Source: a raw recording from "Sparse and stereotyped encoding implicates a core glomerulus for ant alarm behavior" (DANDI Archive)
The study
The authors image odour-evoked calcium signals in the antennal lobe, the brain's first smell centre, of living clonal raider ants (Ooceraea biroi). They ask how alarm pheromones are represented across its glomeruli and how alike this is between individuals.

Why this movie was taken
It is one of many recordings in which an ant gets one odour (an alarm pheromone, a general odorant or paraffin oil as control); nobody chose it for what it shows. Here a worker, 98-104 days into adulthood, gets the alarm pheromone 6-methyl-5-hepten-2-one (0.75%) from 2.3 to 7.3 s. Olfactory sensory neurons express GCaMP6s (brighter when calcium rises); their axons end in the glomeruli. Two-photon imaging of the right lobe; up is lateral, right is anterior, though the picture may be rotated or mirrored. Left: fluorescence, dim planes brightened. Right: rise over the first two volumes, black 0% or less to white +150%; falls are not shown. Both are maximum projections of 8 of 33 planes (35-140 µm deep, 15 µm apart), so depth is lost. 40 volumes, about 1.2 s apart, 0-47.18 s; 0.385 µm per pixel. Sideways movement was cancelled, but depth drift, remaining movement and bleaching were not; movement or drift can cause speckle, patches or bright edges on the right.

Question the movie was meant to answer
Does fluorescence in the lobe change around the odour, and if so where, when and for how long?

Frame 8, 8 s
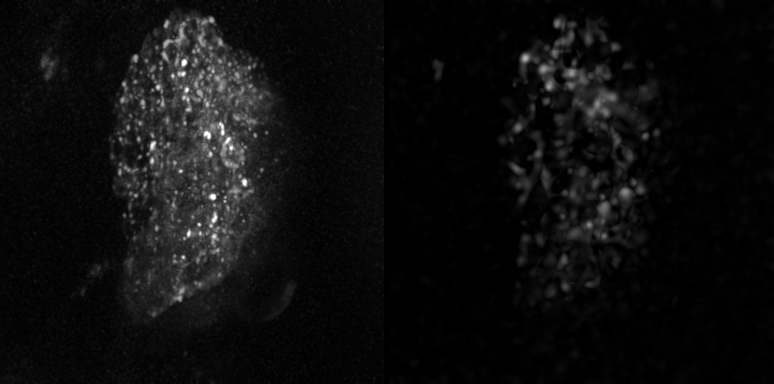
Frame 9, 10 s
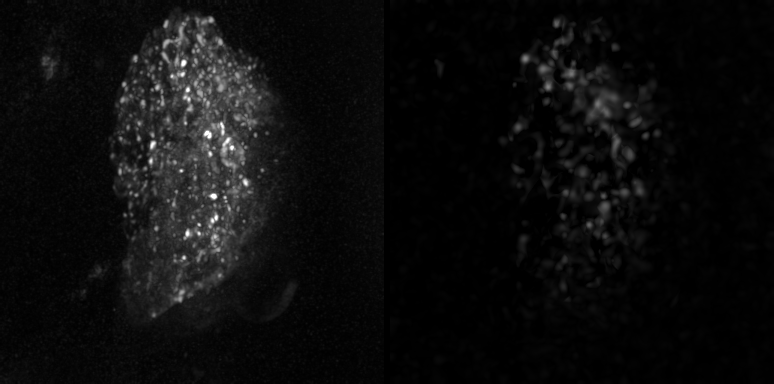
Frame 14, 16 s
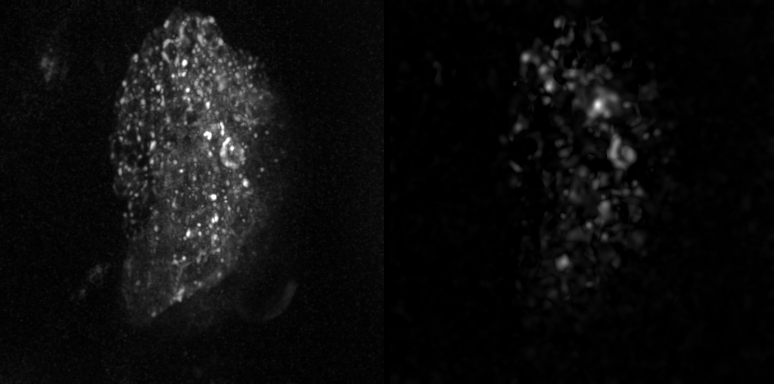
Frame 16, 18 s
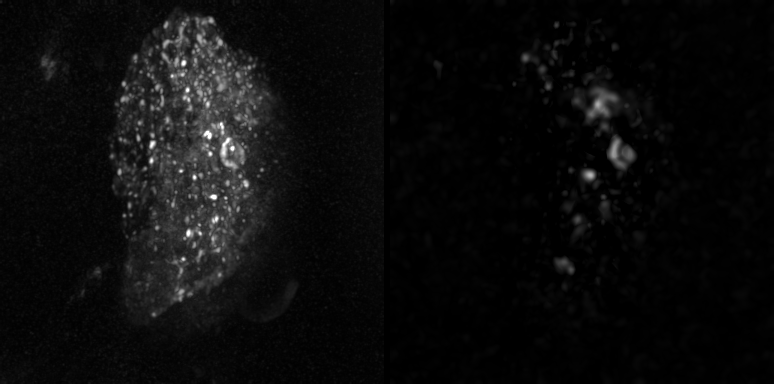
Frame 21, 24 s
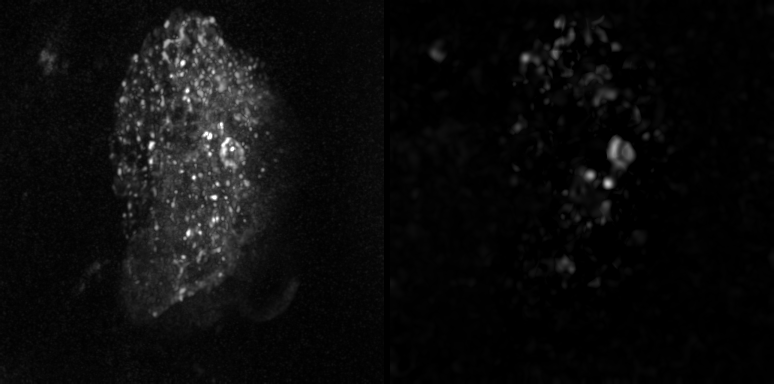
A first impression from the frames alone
Input to one glomerulus stays raised for nearly 40 s after a 5 s odour, with no visible decay. Seen: the ring reaches about 50% above its starting fluorescence by 16-18 s and stays at roughly 50-65% to 47 s. It keeps this level at 18, 25, 34 and 39 s, when the surrounding mesh nearly vanishes, so a displaced rim explains it poorly. Known: GCaMP6s decays within a few seconds, so calcium must be renewed or held. Inference: the neurons may keep firing because of retained odour or slow receptor or odour-clearance kinetics, or the terminals may hold calcium. A plateau in a single alarm-odour channel could act as a lasting alarm state at the first synapse. The background does not mention one.

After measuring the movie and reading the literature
One ant smell channel stays on after odour
In one ant, in all three recordings opened, a single smell-processing unit brightened around the end of a 5-second puff of 6-methyl-5-hepten-2-one and was still bright when recording stopped about 40 seconds later; whether the odour itself caused this could not be tested, because no odour-free recording was available.

The test that matters most could not be run: no paraffin-oil or other-odour recording of this ant was offered. What follows shows that the brightening is real and repeatable in one ant, not that this odour is its cause.

A glomerulus gathers the axons of sensory neurons that normally share one receptor, so one that stays bright suggests a receptor channel that stays active. The first reader's ring is there. It rises from about 7-8 s to roughly 45% by 16 s and stays raised to the end while nearby tissue returns to 0-2%. It is a slow climb and not a plateau.

The display could mislead: it is a maximum over 8 of 33 planes, spaced wider than the ring, the right panel takes the largest rise among planes and hides falls, and baseline is only two volumes. Depth drift could therefore mimic a rise, and the focal lobe does shift at odour onset. Ring brightness even correlates negatively with image match in all three trials. But when only the volumes that best match baseline are used, the ring still rises 1.55-, 1.55- and 1.76-fold and none of 577 comparison tiles exceeds it. Landmarks around it stay put. Drift is an unlikely full explanation, though the full stack would settle it.

The rise starts at volumes 7-8 in 3 of 3 trials and is larger in the single 12% trial, where it later loses about a quarter of its peak. These points favour an odour-triggered response. Against this, other sites in the same ant brighten late with no odour, and one edge of the ring jumps at volume 34 in one trial. Sites that rose after the 12% odour and faded also flared again later. Slow spontaneous activity is therefore a live rival. In two other ants a similar ring is already bright at the start, and its change lies within what movement produces (8 of 205 and 5 of 199 tiles rise more).

The cause is untested. Retained odour, slow receptor termination and calcium held in terminals all fit. Onset at the end of the nominal window need not be an off-response, since the lab's analysis windows imply late arrival. A "lasting alarm state" is not supported by any downstream or behavioural measure.

The source paper could not be read. The nearest opened result is Drosophila Or42b, where a brief odour leaves firing for minutes. What would be new is an ant case with a social odour, at present three trials in one animal. The archive's blank and other-odour trials of this ant are the next test.

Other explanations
1. Odour lingering in tubing, saline film or antenna, sensed by the most sensitive receptor (about 0.3). For: one higher-dose trial is larger, onset is late, odour was not measured. Against: other sites fall within about 15 s, but they may be less sensitive, so not excluded.
2. Slow receptor termination (about 0.3). For: documented in Drosophila Or42b and psyllid neurons. Untested here.
3. Calcium held or amplified at terminals (about 0.2). For: fly terminals keep calcium longer than firing predicts, though with odour present. Untested here.
4. Depth drift bringing a bright glomerulus into a sampled plane (about 0.1). For: planes 15 um apart, ring about 12 um; focal lobe shifts at odour onset; r between ring and image match is negative in 3 of 3. Against: motion-matched volumes, 0 of 577 tiles exceed it; steady replicate trials; fixed landmarks.
5. Spontaneous slow activity or a valve/airflow effect (about 0.2-0.25). For: late unprompted rises elsewhere and in part of the ring; no blank. Against: same onset in 3 of 3 and the dose trend.
6. Bleaching or display scaling (<0.02): bleaching has the wrong sign; clipping is low.
(Rivals 4 and 5 are alternatives to odour-driven calcium; 1-3 divide it. Values are rough.)

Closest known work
Nearest opened: PMC4735300 (passages read). Same: a brief odour leaves one receptor's neurons tonically active for minutes while other receptors stop. Differs: Drosophila, spikes, methyl esters, delivery residue argued against. Left as new here: a possible ant example with an alarm-related ketone, in one animal, seen as terminal calcium only.
PMC4209970 (passages read). Same: psyllid neurons active up to 30 s after 3 s odour. Differs: spikes, not an ant or pheromone.
PMC5960692 (passages read). Same: "prolonged" and "off" calcium responses in fly sensory terminals. Differs: 10 s odours, seconds-scale.
PMC6581506 (passages read). Same: terminal calcium sustained while firing adapts. Differs: odour still present.
PMC11265976 (passages read). Same ant line and method. Differs: another odour, and a response that declines.
PMC13733831 (abstract only). Slow spontaneous events in developing ants.
PMC9941220 (passages read). Names 4-methyl-3-heptanone and 4-methyl-3-heptanol as this ant's putative alarm pheromone.

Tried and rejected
- Two other ants: a ring of similar shape and place is already bright at baseline (disk/annulus 1.95 and 1.82). Late ratio 1.19 and 1.24 against tile maxima 1.30 and 1.24; motion-matched 1.16 and 1.19, with 8 of 205 and 5 of 199 tiles higher. No claim made. Identity as the same glomerulus is by eye.
- Propionic acid as control: lobe moves strongly, no matching glomerulus. Rejected.
- Second bright spot as part of the response: starts at volume 21; a nearby spot starts at volume 33 in rec_15998007. Inconsistent with odour timing. Rejected.
- "Other glomeruli recover, therefore the odour is gone": rejected as proof, because those sites flare again late.
- "Off response": the lab's baseline and peak windows imply delayed odour arrival; a weak earlier rise exists at 12% (16% at 3.6 s). Open.
- "No visible decay" as a general property: slow decay at 12%.

